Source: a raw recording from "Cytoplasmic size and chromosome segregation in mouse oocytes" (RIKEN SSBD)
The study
The authors artificially halve or double the cytoplasm of mouse oocytes, film them alongside controls, and test whether cytoplasmic size affects the acentrosomal spindle and chromosome segregation in meiosis I.

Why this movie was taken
It is one raw recording from a collection made to compare oocytes of different cytoplasmic size. Whether this oocyte is halved, doubled or a control was not recorded, nor was the stage at the first frame. Left panel: confocal fluorescence, a maximum projection of 11 planes 4 µm apart. The archive names no markers; green (EGFP channel) is probably spindle microtubules and magenta (mCherry channel) probably chromosomes, both inferred. Right panel: transmitted light, middle plane only. Scale 0.119 µm per pixel, field 53 µm; 199 frames about 5.03 min apart, from 0 to 995.1 min. No treatment during filming is stated. Jumps of the whole field are probably the microscope re-centring on the chromosomes. Images are smoothed, with gamma 0.8 and one fixed contrast per channel, so a weak channel can show mostly background. Bleaching is uncorrected, and 21 frames are missing and black. The projection hides depth.

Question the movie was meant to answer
How do the spindle and chromosomes behave over time during meiosis I in an oocyte of a given cytoplasmic size?

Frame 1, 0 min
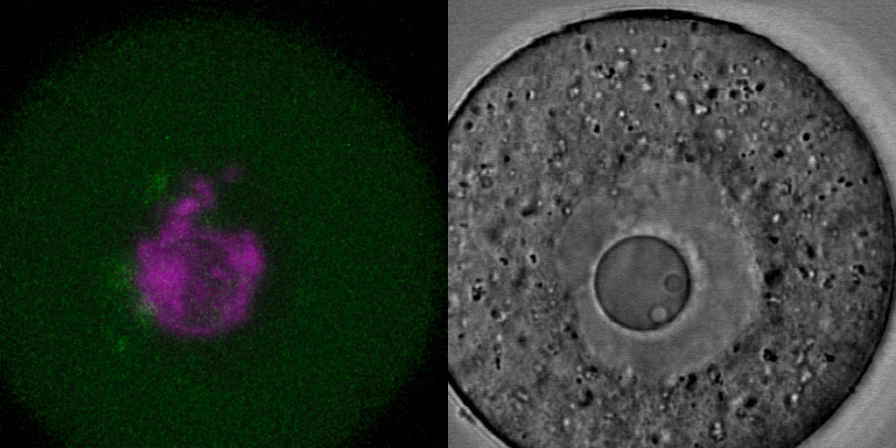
This is a mouse oocyte at the start of meiosis I. It carries 20 bivalents, each a pair of homologous chromosomes held together by crossovers. With no centrosomes, it normally builds its spindle from many microtubule-organizing centres (MTOCs) once the nuclear envelope breaks down. The spindle becomes bipolar, aligns the bivalents and moves to the cortex, where anaphase sends one set of homologues into a small polar body. The experiment asks whether cytoplasmic volume changes how the spindle forms and how faithfully it segregates chromosomes. The visible outline fits a cell about 58 µm across, against roughly 70–80 µm for normal mouse oocytes, so this is probably a halved one.

The oocyte is still at, or just leaving, prophase arrest. A clear, organelle-free nucleus and an intact nucleolus about 11 µm wide persist in transmitted light. The probable chromosome marker shows partly condensed chromatin wrapped around the nucleolus, with a strand extending into the nucleoplasm, and no separate bivalents yet. The nuclear outline is uneven, which could mean the envelope is about to break down, but one plane cannot settle that. Faint patches of the probable microtubule marker beside the chromatin may be perinuclear MTOCs, and no spindle has formed.

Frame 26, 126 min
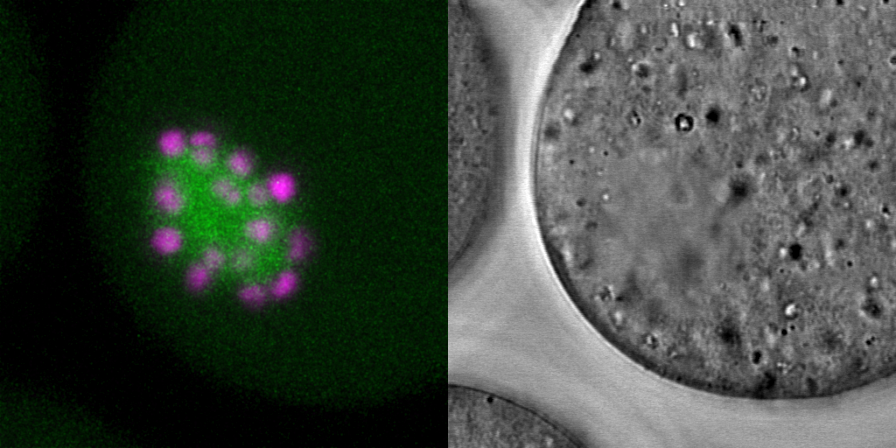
The oocyte has resumed meiosis and is in prometaphase, building a microtubule mass and spreading its bivalents over it. The nuclear boundary and nucleolus were gone by 20 min, so envelope breakdown came earlier, and the chromatin had drawn into a compact clump. The probable microtubule marker then rose, first around the clump at 40 min and, by 60 min, also among separating bivalents. Breakdown probably releases Ran-GTP and other factors that promote microtubule growth near chromosomes.

By 106–126 min, rounded, separate bivalents lie mostly around a dense microtubule core. In other mouse oocytes, growing microtubules and kinesins push chromosome arms outward, and the bivalents form a belt before congressing. This arrangement fits that. No two poles or metaphase plate are visible, and overlap in the projection hides some of the 20.

The assembly lies nearer one side of the cortex than the nucleus did, although cell rotation could contribute to this apparent shift.

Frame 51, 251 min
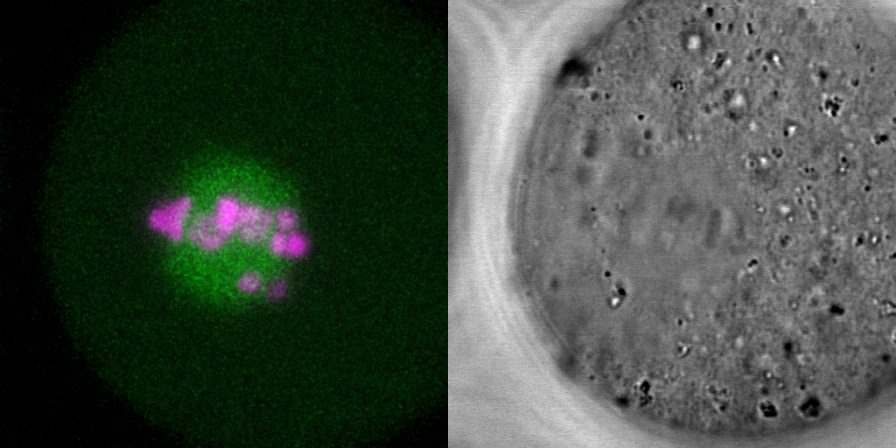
The oocyte turns its microtubule mass into a bipolar spindle and gathers most of its bivalents at the equator, so it is now in late prometaphase. The bivalents still ringed the microtubule core at 146 min. By 166–191 min the probable microtubule marker reached beyond them at two opposite ends, spanning about 25 µm, and several bivalents looked elongated. In other mouse oocytes, kinesin-5 and MTOC sorting drive this bipolarization, and the stretching fits opposing pulls on homologous kinetochores, which this movie cannot resolve.

Congression followed. By 251 min most chromatin forms a band across a broad spindle that measures only about 19 µm in projection, probably because it has begun to tilt. One or two bivalents remain off the band toward one pole, so alignment is incomplete; they may still lack stable attachments to both poles.

The spindle axis has turned, by its own rotation or the cell's, and lies roughly parallel to the nearest cortex. Rather than approaching it, the chromosomes have gone from about 15 to 22 µm from that cortex in projection, so they moved inward or the cell rolled. The organelle-poor zone now reaches that cortex, perhaps reflecting actin-based remodelling near the chromosomes.

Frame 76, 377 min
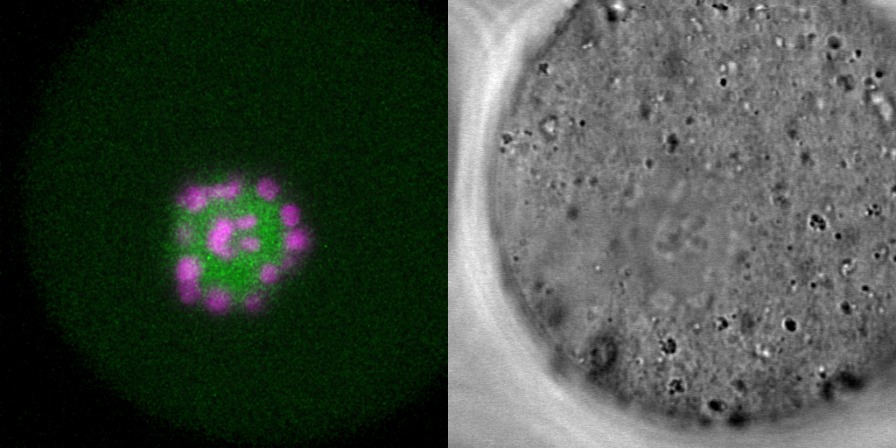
The spindle has probably swung to stand nearly upright to the imaging plane, so the oocyte now shows its chromosome plate from a pole. The band of bivalents opened progressively through 271 and 291 min into a rosette by 312 min, an outer ring about 16 µm across with a few inside. A return to the prometaphase belt is the alternative, but at 377 min the single transmitted-light plane catches inner and probably some outer chromosomes together, which favours a fairly flat plate.

From 312 to 377 min the bivalents shift only modestly and do not separate, as expected while kinetochore attachments mature and the spindle checkpoint restrains APC/C. Neither is reported here, and a bivalent displaced along the axis would be hidden.

Organelles have re-entered part of the clear zone near the side cortex, although the plate stays about 22–24 µm from the nearest cortex in projection, much as at 251 min. Spindle turning and whole-cell rotation both fit; approach to cortex above or below cannot be judged.

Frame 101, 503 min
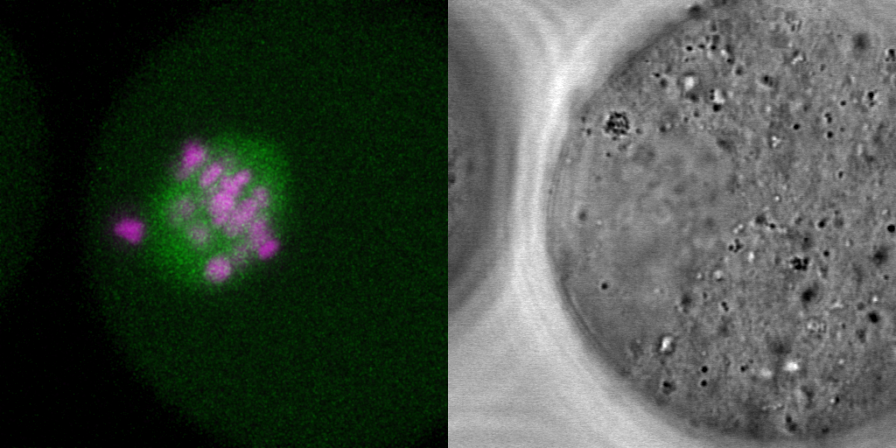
The oocyte still has not entered anaphase. Its spindle tilts from the end-on view toward a side view, and one chromosome, probably a whole bivalent, now lies far off the plate. The rosette persisted to 417 min. By 442–462 min it narrowed obliquely, and by 482–503 min the probable microtubule marker extended on both sides of a ragged band, supporting the earlier end-on reading.

The outlying chromosome appears between 462 and 482 min, about 12 µm from the plate, and stays a few micrometres from the cortex at 503 min, beyond the main microtubule signal. It may have left the plate after losing or mis-making its attachments, or have been hidden along the axis until the spindle tilted. One lone chromosome is not homologue segregation. If it stays unaligned, the homologues risk going to the same pole, since the oocyte checkpoint can tolerate a few misaligned bivalents.

The plate now lies nearer the side cortex, and the organelle-poor zone reaches it. Actin-driven spindle migration would explain this, but whole-cell rotation may contribute.

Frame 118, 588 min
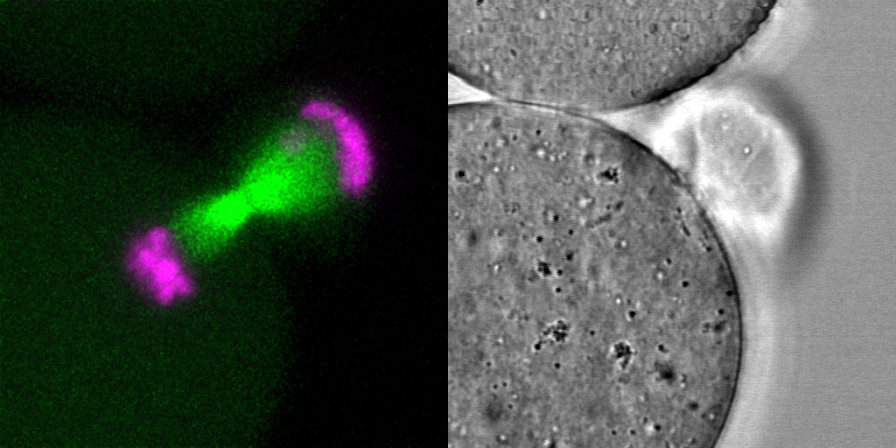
The oocyte has completed homologue separation and is in late anaphase or telophase I, extruding its first polar body. First the outlying chromosome returned: it stayed 10–12 µm from the plate until 528 min, lay over the spindle by 533 min and close to the plate by 538 min. Alignment was still not perfect, as one bivalent, perhaps the same one, sat about 4–5 µm off the plate on that side at 553–563 min.

Anaphase began between 563 and 568 min, probably when the checkpoint released APC/C and separase cut arm cohesin; the checkpoint of mouse oocytes can allow this with a rare misaligned bivalent (PMC3898714). At 568 min two sets already stood about 9 µm apart inside a still barrel-shaped spindle, the cortical one a straight row and the other more ragged. By 583 min they were about 25 µm apart and the polar body had bulged out, so anaphase and extrusion took roughly 15–20 min. Now one set lies in the oocyte and one caps the far side of the polar body. Between them, the probable microtubule marker has brightened into a waisted bundle, fitting antiparallel midzone microtubules squeezed by an actomyosin furrow.

Before anaphase, the blurred, narrower cell outline suggests that the spindle lay toward the upper or lower cortex. A faint chromatin patch behind the polar-body set could be a laggard or lie out of focus. Chromosomes overlap in both sets, so equal segregation is unproven.

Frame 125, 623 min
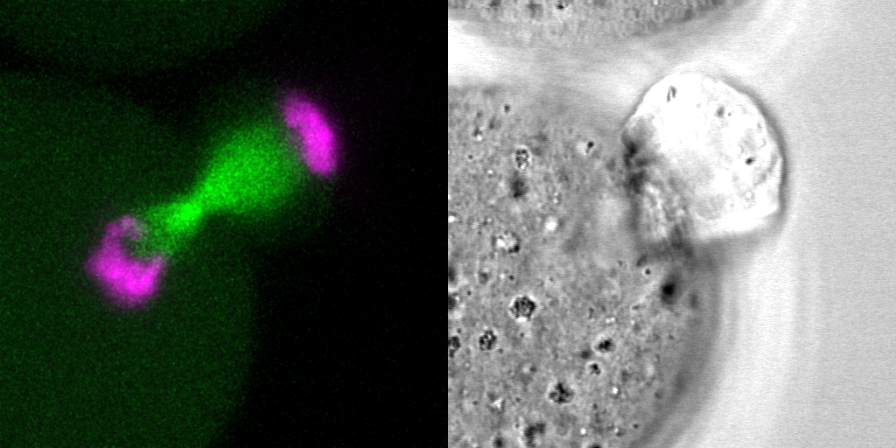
The oocyte is now in telophase I, squeezing the central spindle toward a midbody while the polar body rounds up. The two chromatin sets stay about 25–28 µm apart, so spindle elongation has largely finished. The probable microtubule marker narrows to a thin waist nearer the oocyte's set, leaving a broad cone in the polar body. This fits actomyosin ring closure around antiparallel microtubules, but neither the ring nor final abscission is visible. Small granular fragments gather in the cleft between the two cells from about 603 min.

The faint chromatin patch lay near one end of the polar-body set by 593 min and joined it by 598–603 min. It therefore probably belonged to that set, as a late-arriving chromosome or part of a curved array seen obliquely. The set then became a compact bar, while the oocyte's set opened into a hook by 613–623 min. Both changes could reflect chromatin rearrangement or tilting.

The polar body, about 18 µm wide, was already sharp at 583 min, blurred at 588 min and sharp again from 593 min, so a change of focal plane explains this. The division axis also rocked by about 20° and back, which fits some rolling of the cell. No metaphase II spindle has formed.

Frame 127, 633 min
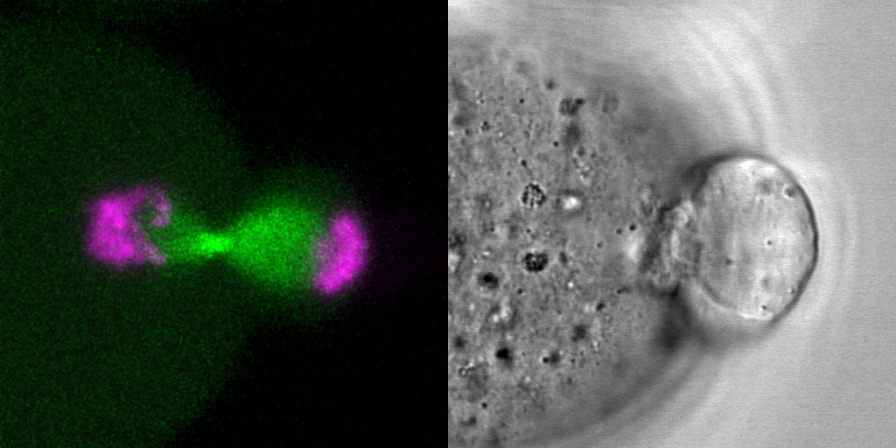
The oocyte is still in telophase I, pinching its central spindle further while the two chromosome sets stay about 27 µm apart. The probable microtubule marker now thins to a narrow neck between the cells, with its brightest spot at the neck, which fits antiparallel microtubules being compacted into a midbody by the closing actomyosin ring. Signal persists through the neck, so the cells have probably not been severed.

The microtubules on the oocyte side look sparser, while those in the polar body spread into a fuller bulb. This unevenness probably reflects early central-spindle disassembly and a constriction site nearer the oocyte's set. The oocyte's chromosomes form a cup with two arms pointing toward the midzone, and the polar-body set curves the same way, toward the spindle.

The spindle and polar body swung together by about 40°, so the whole oocyte probably rolled. The polar body has become rounder, losing its flattened edge.

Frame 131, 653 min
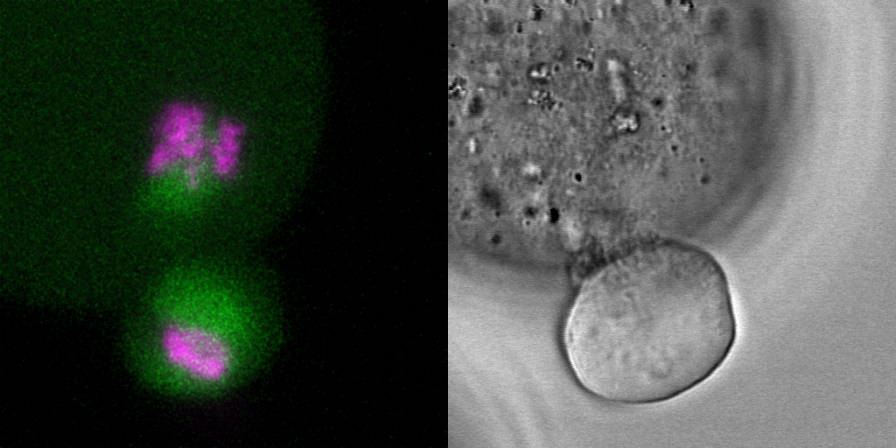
The oocyte is dismantling its central spindle, ending the visible microtubule link to the polar body. At 643 min the neck had thinned, and the bright spot there had shrunk to a small, much dimmer focus. By 648 min the probable microtubule marker was nearly interrupted there, and by 653 min a clear gap separates a short patch beside the oocyte's chromosomes from the polar-body signal. Midzone microtubules have probably depolymerized at a nearly closed cytokinetic bridge. The cells still touch, and a dim or out-of-plane bridge could remain, so abscission is unproven.

The marker now spreads more diffusely through the polar body, as expected if its half-spindle is releasing tubulin. The oocyte's patch may be a half-spindle remnant or the seed of a metaphase II spindle, but no bipolar shape exists yet.

The oocyte's chromosomes split into lobes with a gap, while the polar-body set becomes a small oval with a paler centre. Loosening or a changed viewing angle could explain both. Chromosomes and polar body swung together by roughly 80°, so the oocyte kept rolling.

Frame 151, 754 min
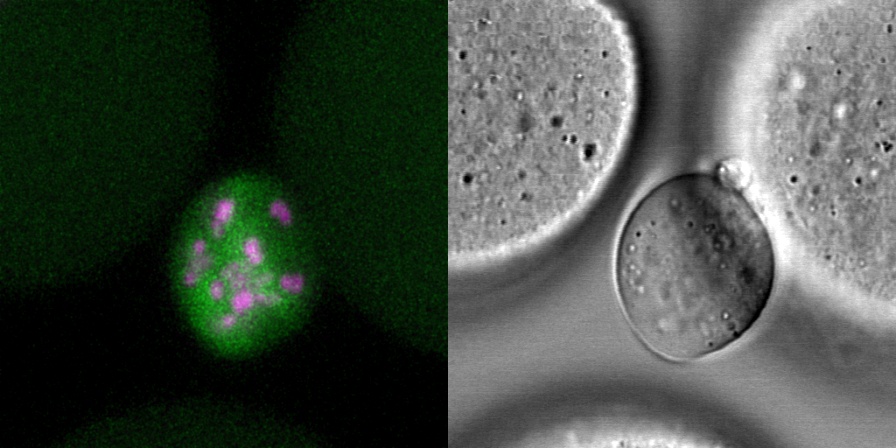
The polar body is losing its chromosome array, while the oocyte appears to begin meiosis II. By 663–668 min the oocyte's chromosomes spread over a rounded mass of the probable microtubule marker. By 679–689 min that mass has lengthened to about 15–17 µm, with microtubules reaching beyond most chromosomes at two opposite ends, as in an early bipolar meiosis II spindle with incomplete alignment. This favours the earlier patch seeding a new spindle over mere remnant decay. At 704–724 min one microtubule end projects past the chromosomes as the structure slides out of the field, so a metaphase II plate cannot be confirmed.

In the polar body, the compact set loosened by 668 min, broke into clusters by 689–719 min, and lies scattered as separate bodies at 739–754 min. They stay condensed with no nucleus visible, so CDK1 activity probably remains high. The microtubule marker fills the cytoplasm diffusely; without an organized bipolar spindle, little may hold the chromosomes together. Early degeneration is possible, though the outline stays smooth. Overlap prevents counting the expected 20.

The two sets moved apart, from about 25 µm to at least 36 µm in projection by 719 min. The polar body now sits in the cleft between its own oocyte, where granular fragments mark the contact, and a neighbouring oocyte. Polar body drift after severing, or chromosome movement along the cortex, could explain the separation; abscission remains unproven.

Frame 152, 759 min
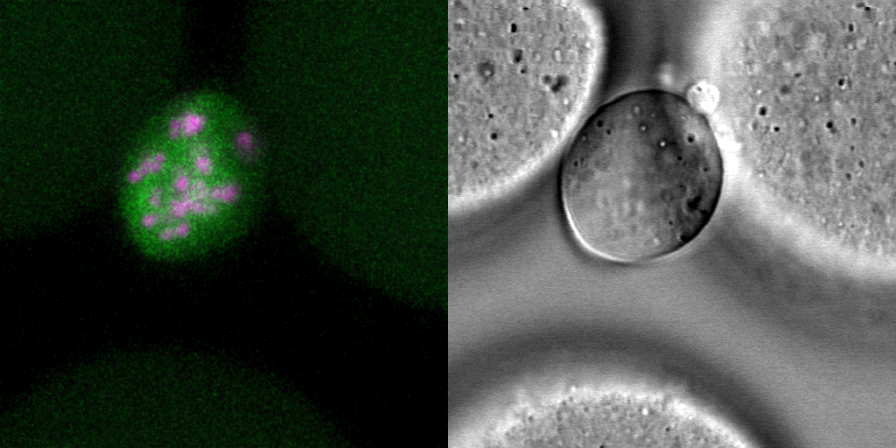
The polar body mostly rolls and slides over this interval, carrying its scattered chromosomes with it. Most clusters keep their neighbours while the pattern turns by very roughly 15–20°, so little spreading is needed to explain their new positions. Several bodies are now better resolved, probably because the new angle reduces overlap, and they still cannot be counted reliably.

The chromosomes remain condensed, with no nucleus or bipolar spindle visible, which fits a polar body held in an M-phase-like state. The probable microtubule marker stays diffuse and much brighter than in the adjacent large cells. The polar body probably retains marker inherited with its half-spindle, perhaps partly as disorganized microtubules, although differences in expression or depth could contribute.

It shifts toward the cleft between its neighbours and looks rounder; rolling or relaxed contact could explain this. Its smooth outline gives no added support for degeneration. The oocyte's own chromosomes remain out of view, so meiosis II progress cannot be judged.

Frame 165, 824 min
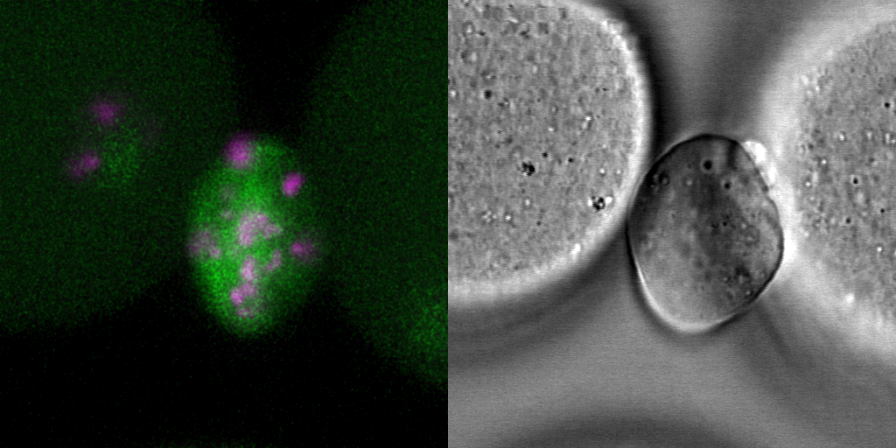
The polar body stretches as it settles between its own oocyte and a neighbouring one, while its chromosomes stay condensed but poorly organized. It lengthens from about 21 to 24 µm, mostly by 779 min, probably squeezed or pulled at these contacts. By 794–814 min several chromosomes form a loose row along its long axis, yet three or so remain near its edge. The probable microtubule marker shows no poles flanking that row, which has partly broken into clusters by 824 min. Brief alignment by disorganized microtubules or a changed viewing angle could explain this. Its outline becomes uneven beside its own oocyte, so my earlier "smooth outline" no longer holds; local pressure or early degeneration are possible.

The oocyte's own microtubules return at the edge of the field at 819–824 min, as a patch near its cortex with a little chromatin on the far side at 819 min. This fits one end of its meiosis II spindle, but too little is in view to judge alignment.

A different set of chromosomes comes into depth in the neighbouring oocyte from about 789 min, resolving into two dim clusters about 6–7 µm apart beside a faint microtubule-marker patch by 824 min. That cell lies on the opposite side of the polar body from the oocyte that extruded it, so its chromosomes do not report this oocyte's meiosis.

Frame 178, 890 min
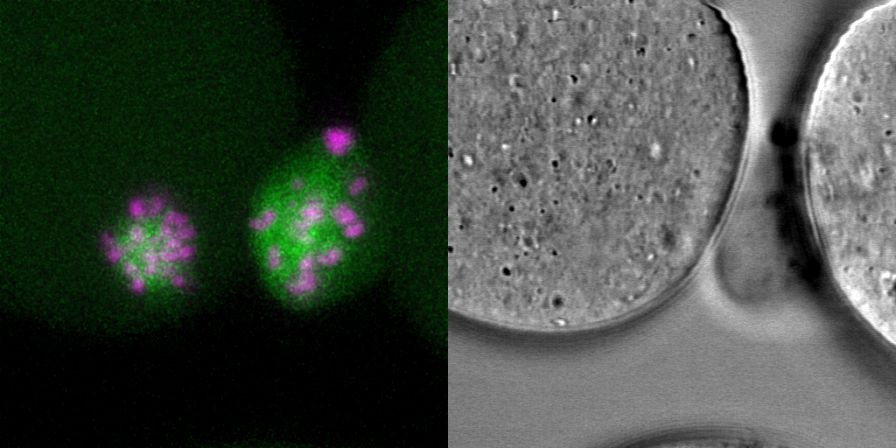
The polar body shortens and keeps its chromosomes condensed and scattered, without a bipolar spindle. Its microtubule signal shrinks from about 21 µm long at 824 min to about 17 µm by 854–890 min, so the earlier stretching was reversible or partly a matter of viewing angle. Its outline bulged beside its own oocyte by 834–844 min, and a small round body lies in that cleft by 854 min. By 890 min the body overlaps a bright chromatin cluster at the polar body's tip, but similar round bodies already lay in this cleft at 739–759 min, so this adds only weak support for fragmentation or degeneration.

The oocyte's own assembly shows only its edge: the microtubule patch near its cortex at 829–839 min, larger than before and with chromatin beyond it at 829 min, then chromatin alone at 885 min. The oocyte therefore keeps condensed chromosomes beside microtubules, as expected in meiosis II, without revealing a plate.

The neighbouring oocyte shows an arc of chromosomes beside a rounded microtubule patch at 844–849 min, then a rosette around it at 854 min. The focal plane jumped between those times, so this assembly largely came into depth. From 869 to 890 min, well over a dozen bodies cover a mass about 12 µm across, smaller than this oocyte's meiosis I rosette. That size fits meiosis II, but the neighbour's stage is not established; a belt or a tilted plate both fit.

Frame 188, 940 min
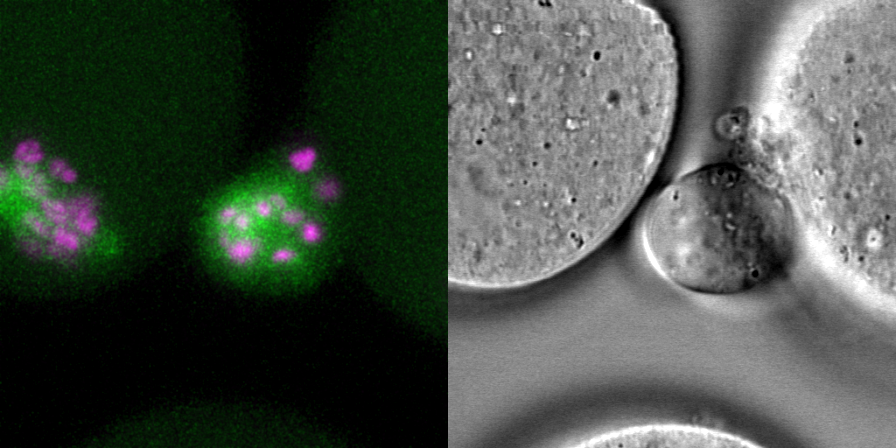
The polar body becomes rounder from 915 min and still does not organize its chromosomes. It enters focus, revealing granules and blebs along the side touching its own oocyte. Its chromosomes stay condensed and scattered, and the probable microtubule marker remains diffuse without poles. The small round body now lies about 4 µm beyond the bright cluster, so the suggestion that it contained that chromatin is weaker; fragmentation or degeneration remains plausible. The oocyte's own spindle lies outside the field throughout most of this interval, so its meiosis II progress cannot be judged.

The neighbouring oocyte supplies the visible spindle. Its chromosomes still ringed the microtubule mass at 900 min, but by 905–915 min the probable microtubule marker reached past them at two opposite ends, and by 925–930 min it spanned about 17 µm, with a broad end deep in the cytoplasm and a fainter tip toward the cortex. Motor sorting of antiparallel microtubules could build this, although the switch within 5 min suggests that turning also exposed the axis. The chromosomes sit off-centre toward the cortical tip, with a second group to one side, so no metaphase plate is evident. A smoother patch of cytoplasm at the spindle site until about 930 min confirms that it belongs to this neighbour.

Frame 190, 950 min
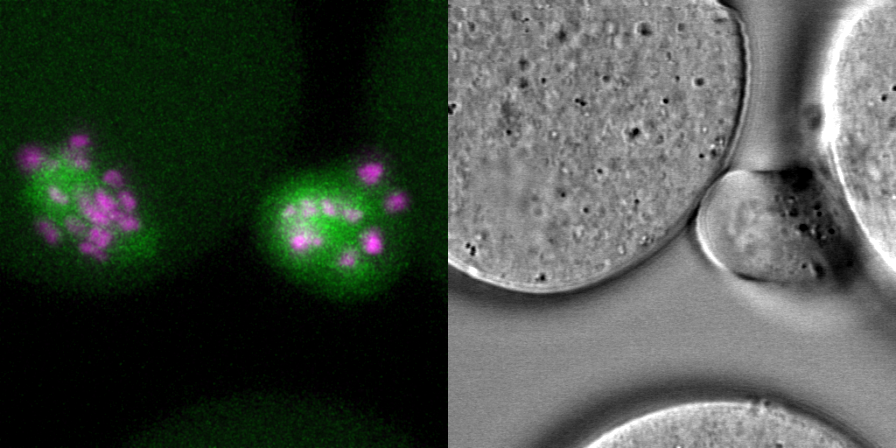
The polar body keeps nearly the same pattern of condensed chromosomes, with two clusters still near the edge facing its own oocyte, so no new spindle has organized them. It looks flatter and shows several dark, vacuole-like inclusions on that side. The transmitted-light focus has also changed, so these add only weak support for degeneration and do not prove fresh deformation. The oocyte's own chromosomes remain out of view.

The neighbouring oocyte still has an elongated spindle without a metaphase plate. Re-centring brings most of the structure into view, with the probable microtubule marker spanning about 17 µm from a brighter deep end toward a faint cortical tip. Most chromosomes cluster toward the cortical side, but several lie along the flanks and two sit at or just beyond the deep end. They are probably still congressing, though a tilted belt could look similar in projection. Part of the assembly lay outside the field at 940 min, so these outliers need not have moved there. No two separated sets indicate anaphase in this neighbour.

